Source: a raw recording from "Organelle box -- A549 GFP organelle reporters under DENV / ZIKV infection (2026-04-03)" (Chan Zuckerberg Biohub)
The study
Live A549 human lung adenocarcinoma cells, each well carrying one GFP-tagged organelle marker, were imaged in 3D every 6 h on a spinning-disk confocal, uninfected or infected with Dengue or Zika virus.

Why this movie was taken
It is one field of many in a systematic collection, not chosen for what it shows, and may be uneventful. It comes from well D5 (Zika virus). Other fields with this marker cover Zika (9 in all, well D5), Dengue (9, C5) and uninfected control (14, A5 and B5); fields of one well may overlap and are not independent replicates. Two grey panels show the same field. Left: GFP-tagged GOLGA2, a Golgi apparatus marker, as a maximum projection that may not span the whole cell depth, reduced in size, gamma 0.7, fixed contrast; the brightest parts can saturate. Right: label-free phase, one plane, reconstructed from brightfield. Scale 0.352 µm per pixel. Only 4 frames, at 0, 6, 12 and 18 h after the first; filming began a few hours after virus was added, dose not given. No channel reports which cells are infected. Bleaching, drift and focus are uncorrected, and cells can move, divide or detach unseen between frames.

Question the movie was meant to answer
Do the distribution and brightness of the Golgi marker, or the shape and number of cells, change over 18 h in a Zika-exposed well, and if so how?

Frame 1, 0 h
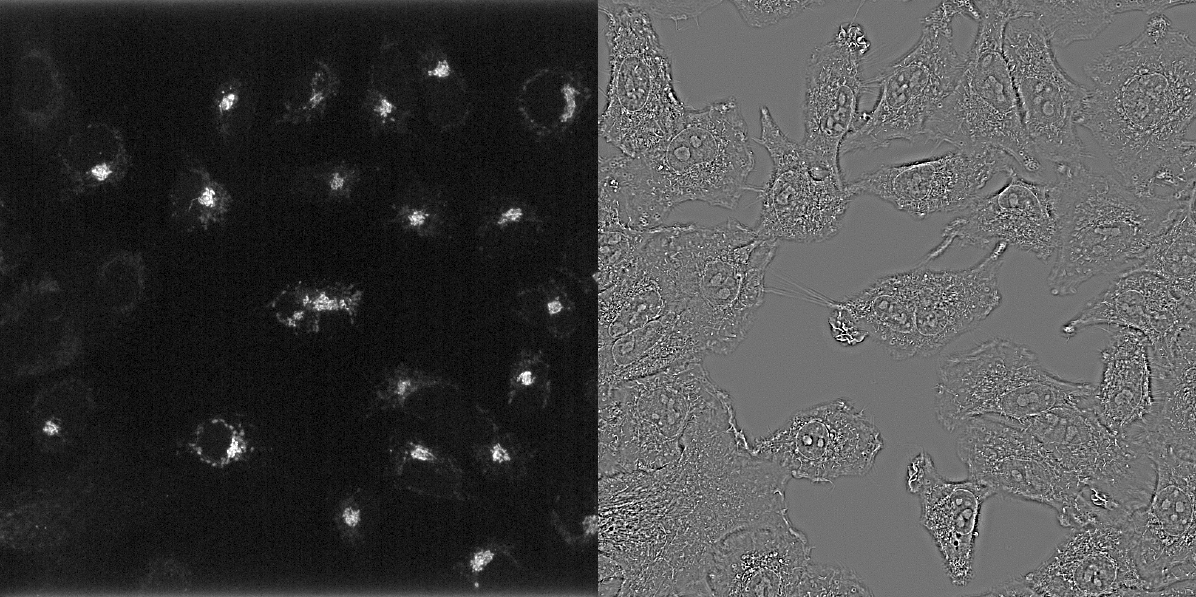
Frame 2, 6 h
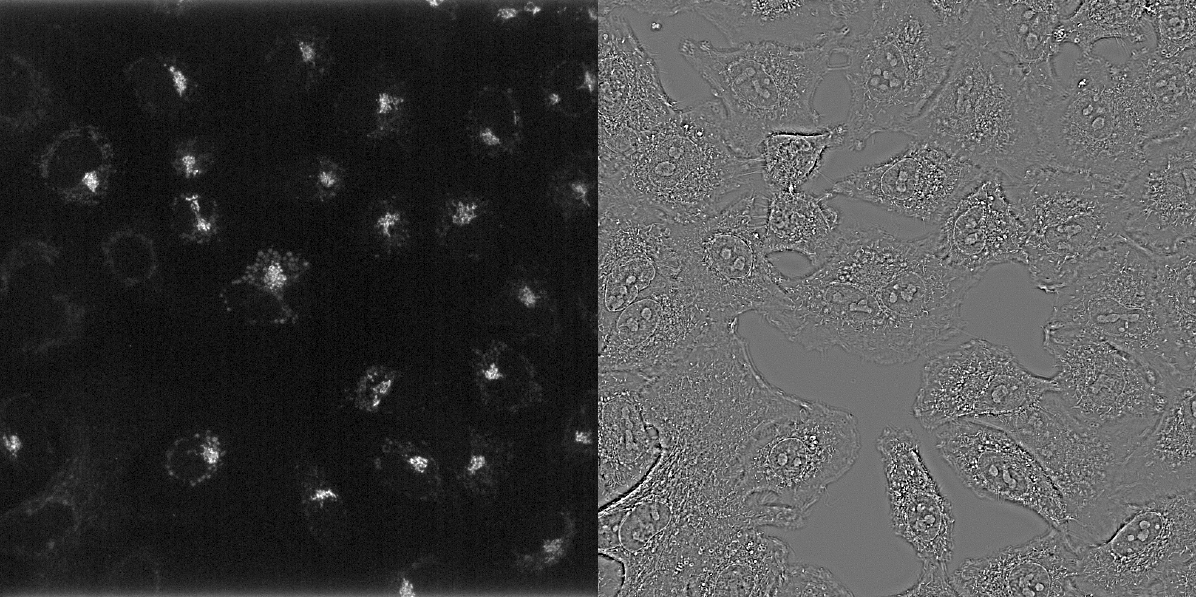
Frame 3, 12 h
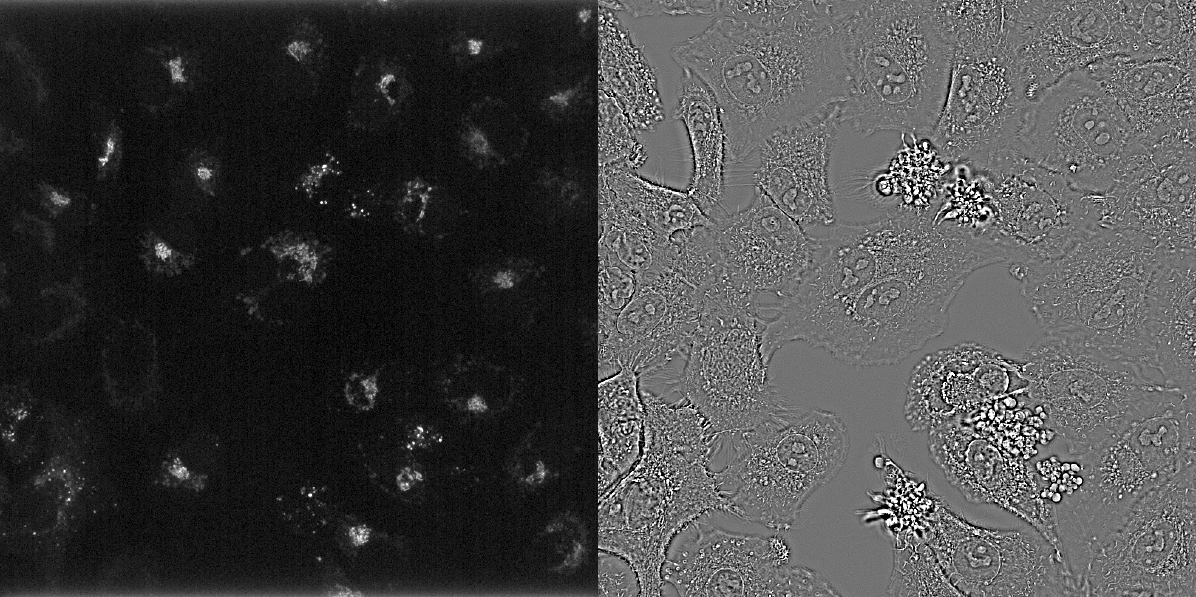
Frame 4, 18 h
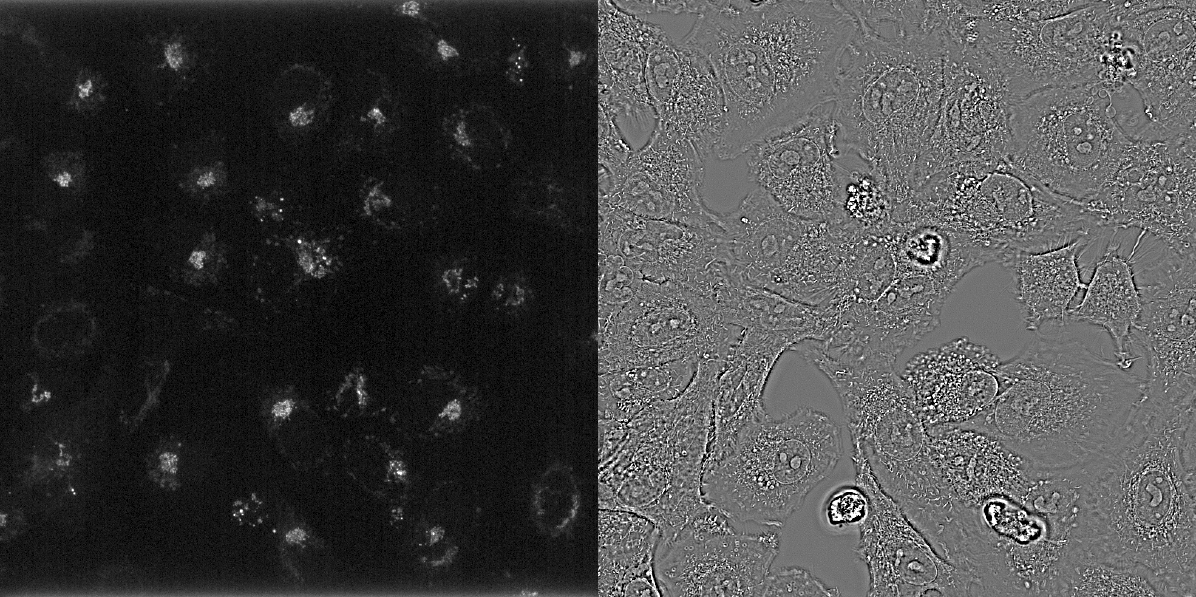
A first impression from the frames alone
A Golgi opens stepwise around a juxtanuclear compartment while the cell survives. In what is probably the same cell, GOLGA2 goes from a compact mass (0 h) to pieces around a dark centre (6 h), a closed ring matching a granular body beside the nucleus (12 h), then two arms in a vesicle-crowded but attached cell (18 h). The notes date the ring to 12 h, but the hollow arrangement is already suggested at 6 h, before any clear local death, so it is less likely to be only an engulfed corpse. From other work, Zika gathers remodelled ER into a juxtanuclear viroplasm close to the Golgi. A growing viral compartment pushing the ribbon apart is an inference; a vacuole, centrosome-centred ring or projection overlap could look the same.

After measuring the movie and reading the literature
Golgi opens into a ring in virus-exposed cells
In one cell of a Zika-exposed field the compact Golgi opened over 12 hours into a hollow ring beside the nucleus; similar hollow Golgis made up 16 of 173 scored late in four virus-exposed fields and 0 of 86 in two uninfected fields, but what fills the ring was not tested.

What cannot be tested comes first. Nothing here marks virus, ER or centrosome, and only maximum projections exist, so the contents of the ring, its cause, and whether layers at different depths merely overlap are all open.

What is seen: in one cell of the Zika-exposed field, GOLGA2 is a single mass at 0 h, pieces around a dark centre at 6 h, a closed ring 11-12 µm wide at 12 h and two arms at 18 h, while the cell stays attached. Its hollow score goes 1.1, 5.7, 6.9, 5.0 and its signal stays within 7573-11224 units. The sharp granular body inside the ring appears only at 12 h, beside blebbed debris, so an engulfed corpse or vacuole is possible for that frame; it does not explain 6 h or 18 h well.

The form repeats. In label-hidden scoring of late Golgis, strict hollow ones were 16 of 173 in four exposed fields and 0 of 86 in two uninfected fields, or 14 of 171 without the index cell. A detector gave 10 hits above threshold, all in exposed fields at 12-18 h, and real rings pasted into control frames scored above every control Golgi. A second cell, in Zika_2, went from compact to ring between 6 and 12 h.

Several measurements narrow this. At 0-6 h strict rings were 5 of 154 exposed and 1 of 68 uninfected, no difference; the later rise is P 0.04 strict but P 0.10 loose. Loose rings were already commoner in exposed fields early, 15/154 v 1/68, which could be early infection or a well difference. Of the 16 late hits about 10 lie beside a visible nucleus, 1 overlies it, 5 are unclear and about 6 are near debris. I had seen labelled sheets before scoring, and there is one well per virus and two control fields, so P values only describe these fields.

The nearest paper opened, PMC8699624, shows in fixed SNB19 cells that Zika builds a toroidal juxtanuclear viroplasm, indents the nucleus and leaves GM130 on its surface or core; PMC13288479 places Zika vesicle clusters at the microtubule-organizing centre in A549. A Golgi opened around such a compartment is my best guess, about 50% for the late excess and 40% for the index cell. Against it, Dengue_6 shows as many rings (5/41), though Dengue viroplasms were reported to mature only at 48 h, and general Golgi stress is published for both viruses.

What is left as new is small: the opening followed over time in two living cells. The first reader's observation holds; its viral explanation is plausible and untested. Staining hollow-Golgi cells for viral RNA, ER and centrosome, z-stacks, and blind scoring of all 32 fields would decide it.

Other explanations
1. General virus- or death-related Golgi stress or fragmentation that looks ring-like, no compartment inside: about 25%. FOR: scattered Golgis and dying cells in the same fields, debris near about 6 of 16 hits, published GM130 dispersal for both viruses. AGAINST: most hits are organised rings in attached cells.
2. Engulfed corpse or vacuole: about 25% for the index cell's 12 h body, under 5% for the late excess. FOR: sharp outline, touching blebs, single frame. AGAINST: already hollow at 6 h, two arms at 18 h.
3. Projection of layers at different depths, or an ordinary centrosome-centred ring seen end-on: about 15%. FOR: only maximum projections exist; one control ring at 6 h and early rings in exposed fields show it occurs without late infection. AGAINST: 1/154 uninfected Golgis over all times.
4. Well or clone difference other than virus: about 10%. One well per virus; exposed fields show more loose rings at 0-6 h (15/154 v 1/68) and more detector hits at 0 h, which could be early infection or a pre-existing difference. It cannot be excluded.
5. Clipping hiding holes in controls: under 5%. Uninfected1_4 has the fewest saturated pixels (5-42) and no late rings.

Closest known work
Nearest: PMC8699624 (opened, passages). Zika in SNB19 cells makes a toroidal juxtanuclear viroplasm (23% at 12 h, 79% at 24 h), bean-like nucleus; GM130 goes from one unit to a dispersed structure on the viroplasm surface and/or core (Fig. 3g', by caption). Same: Golgi arranged around a juxtanuclear compartment, on a similar time scale. Differs: fixed astrocytoma cells with viral markers; Golgi not followed over time. Left as new: a live GOLGA2 sequence in A549, without proof of a viroplasm.
PMC13517270 (opened, passages): same group; GM130 at the surface or core of the Zika or NS3-driven compartment; fixed.
PMC13288479 (opened, passages): Zika and West Nile vesicles cluster at the microtubule-organizing centre in A549; no Golgi result in passages read.
PMC8648732 (opened, passages): Zika and Dengue disperse GM130 in BHK-21, Vero and mosquito cells at 48 h; diffuse, not rings.
PMC9640912 (opened, passages): live Dengue ER reporter; no Golgi data.
PMC8435300 (abstract only): Golgi barely visible by electron microscopy in Zika-infected glioblastoma.

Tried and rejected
- Drift by whole-frame phase correlation: failed, inconsistent shifts; cells matched by position and shape.
- 'All rings lie beside the nucleus': rejected by the phase check (1 of 16 overlies it, 5 unclear).
- 'No rings in uninfected wells at any time': rejected, 1/154.
- 'Absent at the start in exposed fields': rejected, 5/154 strict at 0-6 h, one at 0 h; detector above threshold 4 also gave two perinuclear or lobed rings in the main movie at 0 h.
- Signal loss in the index cell: only 8961 to 7573, not the main change.
- Not run: z-stack check of projection, infection staining, nuclear concavity measurement, the unopened fields.

